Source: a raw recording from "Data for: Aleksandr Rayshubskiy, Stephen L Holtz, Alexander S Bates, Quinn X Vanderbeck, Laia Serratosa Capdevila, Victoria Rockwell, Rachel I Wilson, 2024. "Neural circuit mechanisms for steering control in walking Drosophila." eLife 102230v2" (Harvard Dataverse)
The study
The deposit holds 177 volumetric two-photon trials of the central complex in living flies, four experimental and four control. Labels suggest GCaMP6f in E-PG compass neurons, with pump puffs (presumably ATP) meant to activate P-EN1 neurons through the ATP-gated channel P2X2.

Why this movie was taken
It is one control trial, inferred to carry P2X2 without a P-EN1 driver; it was not chosen for what it shows. Top: green is channel 1 (inferred GCaMP6f), magenta the red detector (source unknown). Bottom: green dF/F of the same field, black-red-yellow-white for 0 to 1.0, relative to each pixel's 20th percentile. 250 frames, 0.2421 s each, 0 to 60.5 s. Inferred puffs at 1.5, 8.1, 15.4, 22.6, 30.3, 37.9, 45.5 and 53.3 s; substance, dose and site unrecorded. Each frame averages 3 volumes of 16 planes (nominal step 6 µm), so depths overlap. Smoothed, no motion correction: brain movement can change dF/F. The recording is dim, and scattered dF/F mottling is mostly noise. Neuropil, orientation and scale are unknown; walking is not shown.

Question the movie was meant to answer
Without a P-EN1 driver, does the green signal change over the trial or around the puffs, and if so where and when?

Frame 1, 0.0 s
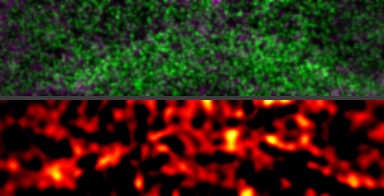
The E-PG compass neurons, presumably the GCaMP6f-labelled cells here, hold the fly's sense of heading. In other work, their dendrites tile the ring-shaped ellipsoid body and their axons reach the protocerebral bridge and gall. Recurrent excitation and broad inhibition confine activity to one "bump", about 100° wide in the ring, which appears as one peak on each side of the bridge [PMC5440168]. P-EN1 neurons take heading input in the bridge, combine it with turning signals and project back to the ellipsoid body with an offset, pushing the bump round as the fly turns.

The puffs, presumably ATP, would open P2X2 and depolarise any neuron carrying it. Flies have no P2X receptors of their own [PMC3853471], so without a P-EN1 driver the E-PGs should not be recruited by this route. A puff-locked change would point to leaky P2X2 expression, another effect of the puff, or tissue movement.

Now, 1.5 s before the first puff, the E-PG arbors show only weak calcium signal, in a broad arch cut off by the edge of the field. It is probably part of the ellipsoid-body ring, not the bridge: other recordings of these flies show a similar arch around a dark central hole, with one compact bump in it. Here raised dF/F is patchy, similar patches lie outside the arch, and no bump is convincing. One could also sit in the part of the ring outside the field.

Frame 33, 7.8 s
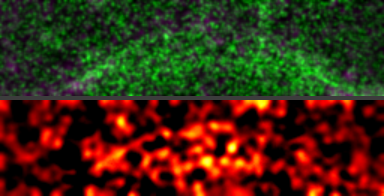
The putative E-PG arbors pass the first puff, at 1.5 s, without a clear calcium response, as expected if nothing driving them carries P2X2. The strongest flank dF/F is already there at 0.5 to 1.2 s, before the puff. Allowing for movement, the arch averages about 3% brighter in the 1.3 s after the puff than before it, about twice its chance variation. A recruited population should do far more.

Patches then favour one flank, the other, and by 7.8 s the centre. A compass bump should persist and move round the ring as a single compact patch; these patches do not carry over from frame to frame, so they are mostly noise.

What does change is the tissue's position. From the start the whole arch sinks slowly toward its base, by about 5% of its visible height by 7.8 s, in the red detector too. The dF/F streaks along the outer rim, strong up to about 5 s, roughly halve as it sinks. The rim itself keeps its brightness, so the streaks mark a fluorescent boundary crossing fixed positions, not E-PG firing.

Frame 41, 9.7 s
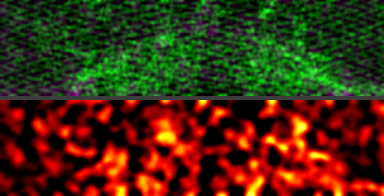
The putative E-PG arbors again show no sustained calcium rise after a puff. The strongest flank patch is already there at 8.0 s, around the second puff's inferred onset (8.1 s). At 8.5 and 8.7 s the arch carries only scattered patches, and over the 1.3 s after onset its mean changes by less than 2%, about its chance variation. With P2X2 lacking a driver this is the expected result, though it cannot show that the puff reached the tissue.

The patches also turn over too fast for a stable bump: the central cluster at 7.8 s has mostly gone 0.24 s later, which suggests noise more than calcium in a persistent group of neurons.

By 9.7 s both flanks are raised around a dimmer midline. In an ellipsoid-body ring this is not what heading activity should look like: E-PGs there carry one bump, and the dim midline at the arch's base is probably the ring's central hole, where few arbors lie. Horizontal interference has also crossed the whole field since 8.5 s, outside the arch as well as in it, so it has no neural origin and makes single frames here harder to trust.

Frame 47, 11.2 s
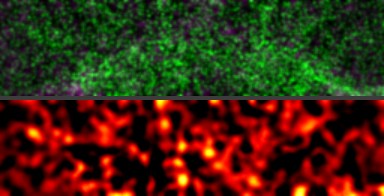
The putative E-PG arbors stay at their weak baseline, and the paired flank signal of 9.7 s does not hold up as activity. Most of it is gone by 10.0 s, one sample later. Recurrent excitation should hold a bump for longer than that, and GCaMP6f would normally leave some decaying signal even if the neurons stopped firing at once. Chance noise, made worse by interference that lasts until about 10.4 s, is therefore the better explanation.

No later patch lasts either: a streak across one flank at 10.9 s has gone by 11.2 s, when scattered spots lie nearer the midline, with similar ones outside the arch. A bump moving round the ring should leave a continuous path, and none is visible, though a weak one could be buried.

The arch itself persists, so the labelled arbors remain in view. By 11.2 s, about 3.1 s after the second puff, they show no delayed or sustained rise, consistent with P2X2 lacking a driver.

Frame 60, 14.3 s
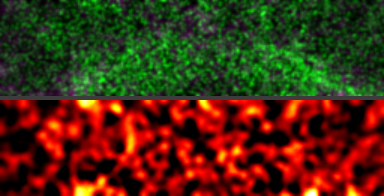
The putative E-PG arbors stay at weak baseline through this puff-free stretch, 3.1 to 6.2 s after the second puff, so no late response has built up. Patches near the midline at 12.1 and 12.6 s have faded by 13.4 s. At 14.3 s the feet of both flanks are raised together, but only one was strong at 13.8 s. Equally bright spots lie beyond the arch, so this pairing is not a convincing sign of activity.

Absence of dF/F has a limit as evidence against a bump, because dF/F is measured against each pixel's own low level. If the fly held one heading for most of the trial, a stationary bump would be largely absorbed into that baseline. The undivided GCaMP6f signal does stay stronger in both flanks than at the crown and midline, but two bright flanks fit the density of arbors around a ring better than one bump. A bump in the part of the ring outside the field would also be missed. What is missing is a clearly moving bump within the visible part of the ring before the 15.4 s puff.

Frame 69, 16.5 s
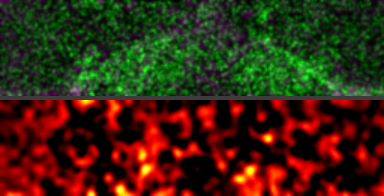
The putative E-PG arbors pass the third puff, at about 15.4 s, without a sustained calcium rise. At 15.6 and 15.8 s, when a fast recruited response should be building in GCaMP6f, the arch holds only scattered patches, and over the 1.3 s after onset its mean brightness is unchanged, within about 0.2%. Three puffs have now produced nothing clear, which fits P2X2 without a driver but still cannot show that the puff arrived.

By 16.5 s the inner parts of both flanks are raised around a darker midline, and the undivided GCaMP6f signal is also unusually dark there. A similar dF/F pairing appears at 15.1 s, before the puff, so the puff need not be its cause. In an ellipsoid-body ring, two matched lobes are not the expected form of heading activity, which is a single bump; the dark midline probably marks the ring's central hole, made darker in this frame by noise. The arch has scarcely moved since 14.3 s, so movement is not a good explanation either. Persistence in the next frames would favour real activity.

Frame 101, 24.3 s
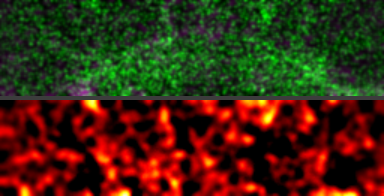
The putative E-PG arbors cross the fourth puff, at about 22.6 s, without a sustained calcium rise. At 23.1 s, about 0.5 s after its onset, one flank is broadly raised and the opposite foot has a smaller patch; by 24.3 s that flank is dim again and the strongest dF/F lies outside the arch. Averaged over the 1.3 s after onset the arch is about 3% brighter than before, with 8 to 9% near its crown. That is about twice the chance variation of such small regions and far short of a strongly recruited population, but a weak, brief response cannot be excluded.

A compact labelled structure above the raised flank, on a thin process leading away from the arch, is distinct at 16.5 and 24.3 s but faint at 23.1 s. Its brightness jumps from frame to frame around a constant level, so this is probably detection noise, and it says nothing about activity or movement.

The paired lobes of 16.5 s fail the persistence test: at 17.7 s the dark midline between them has filled in. One inner-flank patch returns near its old place at 19.2 s, but then fades, so no lasting or clearly moving bump emerges.

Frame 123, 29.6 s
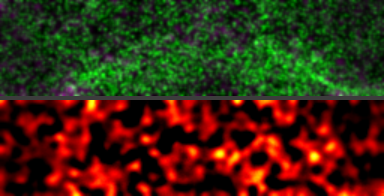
The putative E-PG arbors remain near their weak baseline through this puff-free stretch, about 1.7 to 7.0 s after the fourth puff, with no delayed or lasting calcium rise. Patches raised at the foot of one flank at 25.3 s, near the midline at 27.9 and 28.7 s, and along the flank's inner half at 29.6 s do not join into a continuous path, so they give no good evidence of a moving compass bump.

The rise at 29.6 s is broad, but it precedes the fifth puff at about 30.3 s. It shows how much this signal can vary without a new puff, and a similar rise afterward should not be credited to P2X2.

The tissue is nearly still here: the arch lies slightly nearer its base than at mid-trial average and shifts by only about 1 to 2% of its visible height. The patches keep flickering all the same, which makes noise in a dim signal, not movement, their likelier source.

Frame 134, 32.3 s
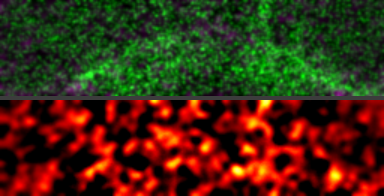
The putative E-PG arbors show one brief rise after the fifth puff (about 30.3 s), but not a convincing recruited response. At 30.6 s they carry only isolated spots. At 31.1 s, about 0.8 s after onset, dF/F brightens in a cluster at the base of one flank, along the lower edge of the field, yet it is back at its usual level 0.24 s later. GCaMP6f from a strongly driven population would probably leave more of a decaying tail. Averaged over the 1.3 s after onset the arch is, if anything, about 1% dimmer than before.

A similarly bright edge patch sits at the opposite foot at 30.1 s, before the puff. Single-frame noise, perhaps amplified where the field cuts the arch, could produce both; a weak, brief response cannot be excluded.

Between about 31 and 32.3 s the whole arch moves toward its crown, by roughly 3% of its visible height. It does this after this puff but not after the four before it, so the puff need not be the cause. By 32.3 s scattered patches lie across both inner flanks, with others outside the arch; nothing sustained has developed, as expected if P2X2 lacks a driver.

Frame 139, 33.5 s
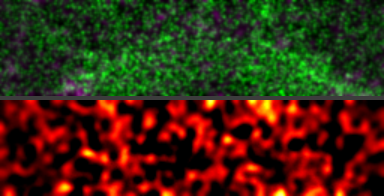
The putative E-PG arbors stay near baseline from about 2.0 to 3.2 s after the fifth puff, so the brief brightening at 31.1 s has not been followed by a late response. This fits P2X2 without a driver, but still does not show that the puff reached the tissue.

The one organised change is at 33.0 s, when raised dF/F strings along the arch's upper edge, across the midline and onto both flanks. A compass bump should occupy a limited group of E-PGs, and broad recruitment should also fill the arch's interior. A thin outline is what a fluorescent boundary shifting slightly outward would give, and the arch has in fact just moved toward its crown by about 4% of its visible height since the puff, in the red detector as well. The rim's own brightness has not risen. The outline breaks up at 33.3 s and is scattered by 33.5 s although the arch keeps its new position, so noise decides how complete the outline looks in any one frame. Neither a sustained rise nor a travelling bump appears.

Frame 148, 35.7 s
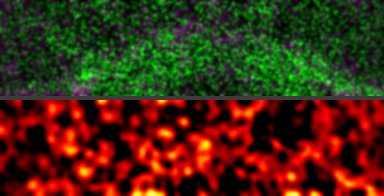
The putative E-PG arbors remain near baseline 3.2 to 5.4 s after the fifth puff, with no late rise of the kind leaky P2X2 might cause. The strongest change, at 34.0 s, is paired streaks high on both flanks. They follow the arch's rim, which is still displaced toward its crown as it was at 33.0 s, so raised dF/F along that edge is expected for as long as the tissue stays there. The streaks have largely gone 0.24 s later without the arch moving back, too fast for most GCaMP6f decay, so noise on top of the displaced edge is the likely reason they stood out.

Patches then recur near the midline at 34.3, 34.5, 35.5 and 35.7 s, but are weak and displaced at 35.0 s. Intermittent firing there is possible, yet they overlap only loosely and resemble spots outside the arch.

If this is the ellipsoid-body ring, a bump passing from a flank to the crown would have to sweep through the sectors between as one patch. Paired flank signal giving way to midline patches does not trace such a path.

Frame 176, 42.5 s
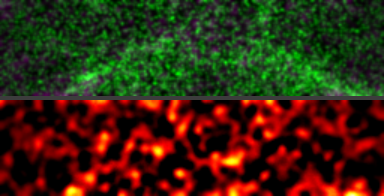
The putative E-PG arbors pass the sixth puff, at about 37.9 s, without a clear recruited response. Over the 1.3 s after onset the arch is brighter by only about 1.5%, its chance variation. At 40.3 s dF/F rises in clusters across the lower inner arch on both sides of the midline, but the clusters have largely gone by 41.3 s. Direct P2X2 drive should begin sooner, so noise or a brief spontaneous change is likelier.

One foot of the arch shows raised dF/F at 37.9, 39.1, 41.3 and 42.5 s, which in isolation looks like a stationary group of active E-PGs. It is not continuous, however: the 37.9 s patch, already there at about puff onset, fades within 0.5 s, and the signal drops between the later samples too. A bump would bridge those gaps, because GCaMP6f decays slowly compared with 0.24 s.

From about 38 s the arch sinks back toward its base, by about 3% of its visible height by 42.5 s, and the dF/F raised along its upper edge since 33.0 s fades with it. That supports displacement as the source of that edge signal.

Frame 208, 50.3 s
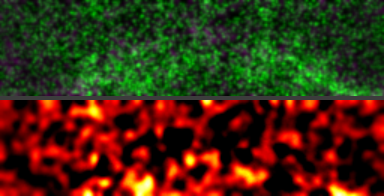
The putative E-PG arbors pass the seventh puff, at about 45.5 s, without a clear recruited response; the arch's mean changes by about 1% in the 1.3 s after onset. At 46.4 s dF/F rises at the base of one inner flank, but a weaker rise there precedes the puff at 45.2 s. By 47.6 s little remains above the lower edge. It strengthens again for one frame at 50.3 s, nearly 5 s after onset and too late for direct P2X2 drive.

The largest event is a movement, and it comes before the puff. Between about 43 and 44 s the whole arch drops toward its base by some 4 to 5% of its visible height, then settles only partly back and stays low to 50.3 s. The red detector shows the same shift, so calcium cannot be its cause; a movement of the fly is one guess.

That displacement carries the bright rim at both feet down onto places that were dimmer before, and dF/F at the feet rises with it, flickering from frame to frame. The foot signals of this stretch are therefore better explained by displaced tissue than by an uneven pair of active E-PG groups.

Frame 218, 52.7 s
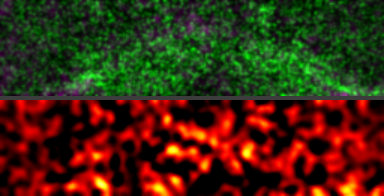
The putative E-PG arbors stay near their weak baseline 4.8 to 7.2 s after the seventh puff, with no late rise. The inner-flank signal of 50.3 s lasts about one frame: by 50.8 s the remaining signal lies nearer the foot, by 51.0 s that side is weaker, and at 52.0 s both feet are dim. Intermittent firing remains possible, but steady bump activity at those sites is not supported.

The feet dim as the arch returns. From about 51 s it moves back toward its crown, by roughly 3% of its visible height by 52.7 s, undoing much of the displacement that began at about 43 s. Signal that fades when the tissue moves back is what displaced labelled arbors would give. Both feet are raised again for one frame at 52.7 s, which shows that noise still adds its share.

New patches also lie high around the midline at 52.7 s, about 0.6 s before the eighth puff, so similar signal afterward should not be credited to it.

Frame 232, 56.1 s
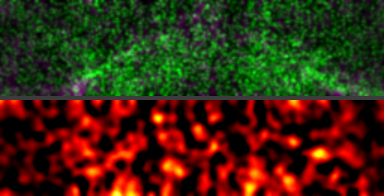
The putative E-PG arbors pass the eighth and last puff, at about 53.3 s, without a clear recruited response, as expected if P2X2 has no driver. Over the 1.3 s after onset the arch is, if anything, about 3% dimmer than before. The midline patches of 52.7 s have already gone by 53.2 s, before the puff.

The best candidate response is a compact dF/F patch on one outer flank at 53.9 s, about 0.6 s after onset. It is absent one frame earlier and gone 0.24 s later, and the smaller patch at 54.4 s lies at a different place on the same flank. GCaMP6f in a few E-PGs that had really fired should decay over more than one frame, so noise is the better explanation.

At 56.1 s both inner flanks carry patches, some nearer the midline. At 2.8 s after onset this is late for direct P2X2 drive, and heading activity in an ellipsoid-body ring should be a single bump. The arch has meanwhile begun to creep toward its crown, by about 1 to 2% of its visible height since about 54 s.

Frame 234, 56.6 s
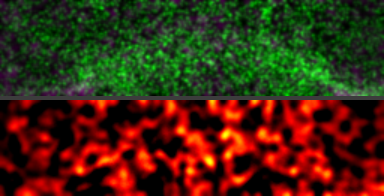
The putative E-PG arbors do not hold the flank activity of 56.1 s, so it gives no good evidence of a stable compass bump. By 56.4 s one flank has lost most of its raised dF/F, while the base of the other stays raised for that one further sample. At 56.6 s that base has weakened too, and patches have appeared across the midline.

A bump sweeping round the ring from flank to crown could look like this. However, the jump takes only 0.24 s with no continuous path through the sectors between, and the undivided GCaMP6f signal at the midline changes no more than it does from frame to frame elsewhere in the trial. The midline also filled in after the pairing at 16.5 s. Noise is the likeliest source. The arch is still moving toward its crown, but only by a small step between these frames, too little to rearrange the patches.

At 3.3 s after the last puff, no late, sustained rise has developed, consistent with P2X2 lacking a driver.

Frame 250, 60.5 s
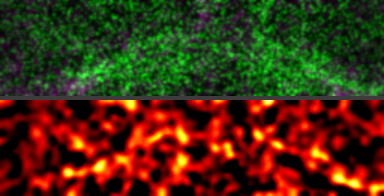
The putative E-PG arbors end the trial with their most sustained organised change, and tissue movement explains most of it. From about 56.6 s the whole arch slides steadily toward its crown, by about 4% of its visible height by 60.5 s, continuing a movement that began about 1 to 2 s after the last puff; the red detector shows it too. As it goes, dF/F builds along the arch's upper edge: parts of the rim appear at 57.6 s, both flanks are outlined by 58.1 s, and the outline persists in varying completeness to 60.5 s.

The rim's own brightness stays within about 1% of normal once this shift is allowed for, so the border has moved over dimmer background without its arbors brightening. The arch has also returned close to where it lay in the first seconds, when the same edge streaks appeared. Its interior is about 3% brighter in the last 2 s; that is far below a bump and could come from a change in depth, though weak E-PG activity is not excluded.

Across eight puffs, no reproducible, sustained calcium response appeared. That fits P2X2 without a driver, but small or brief responses could be hidden, and puff delivery remains unverified.

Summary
E-PG compass neurons hold the fly's heading as one localised activity bump in the ring-shaped ellipsoid body, copied as two peaks in the protocerebral bridge, and P-EN neurons shift it as the fly turns [PMC5440168]. Presumed ATP puffs should excite only neurons carrying P2X2, since flies have no P2X receptors of their own [PMC3853471], so without a P-EN1 driver they should leave the bump alone.

Here the putative E-PG arbors formed a dim, broad arch with a dark hollow at the base of its midline, probably the visible part of the ellipsoid-body ring: other recordings of this line show a similar arch around a hole. Their calcium signal flickered in patches that did not persist from one frame to the next, inside the arch no more than outside it. No bump was seen to hold or travel, although sister recordings, including controls, show compact bumps lasting seconds. The organised changes came from slow movement. The arch sank toward its base by about a tenth of its visible height over the first 25 s, rose at 31 to 33 s, dropped again at 38 to 44 s, and rose from about 51 s back almost to where it began. Edge dF/F followed this, strongest in the first 5 s and from 57.6 to 60.5 s, while the rim itself kept its brightness.

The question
The movie answers partly. No puff was followed by a reproducible, sustained GCaMP6f rise. Allowing for movement, the arch's mean changed by -3 to +3% in the 1.3 s after each puff, averaging +0.9%, which puff times chosen at random often match. In the first half second the average was +1.6%; randomly chosen times seldom match that, but it is one of several windows examined and no region of the arch stands out, so it is weak evidence. The best single candidates, at 31.1 and 53.9 s, each lasted one frame in different places. Signal across the trial was otherwise steady to about 1%, with no bleaching of note. A rise of 15% across about 40° of the ring for 1 s would almost always have stood out; smaller or briefer ones, a bump that never moved, or one in the part of the ring outside the field would not. The result fits P2X2 without a driver, but with no visible bump to displace it is a weak test, and puff delivery is unverified.

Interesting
1. The arch moves by up to a tenth of its visible height, with a quick drop at about 43 to 44 s and a slow return from about 51 s. The red detector moves with it, so this is tissue; fairly sure. Posture, proboscis or gut movement, or slow drift of the preparation, could cause it. Comparing the shift with video of the fly would separate these.

2. No compass bump is visible in this fly. Weak GCaMP6f expression or depth, a quiet fly, or a bump parked outside the field or at one heading could explain it; low confidence in any one. Imaging the whole ring while rotating a visual landmark would test them: a working compass should produce a bump that moves.

3. A compact labelled structure lies on a thin process leading away from the crown side of one flank. Its average brightness is constant and its flicker is noise, so it is probably an E-PG neurite or a neighbouring fibre; identity is a guess. Individual depth planes and a high-resolution anatomical stack would identify it.

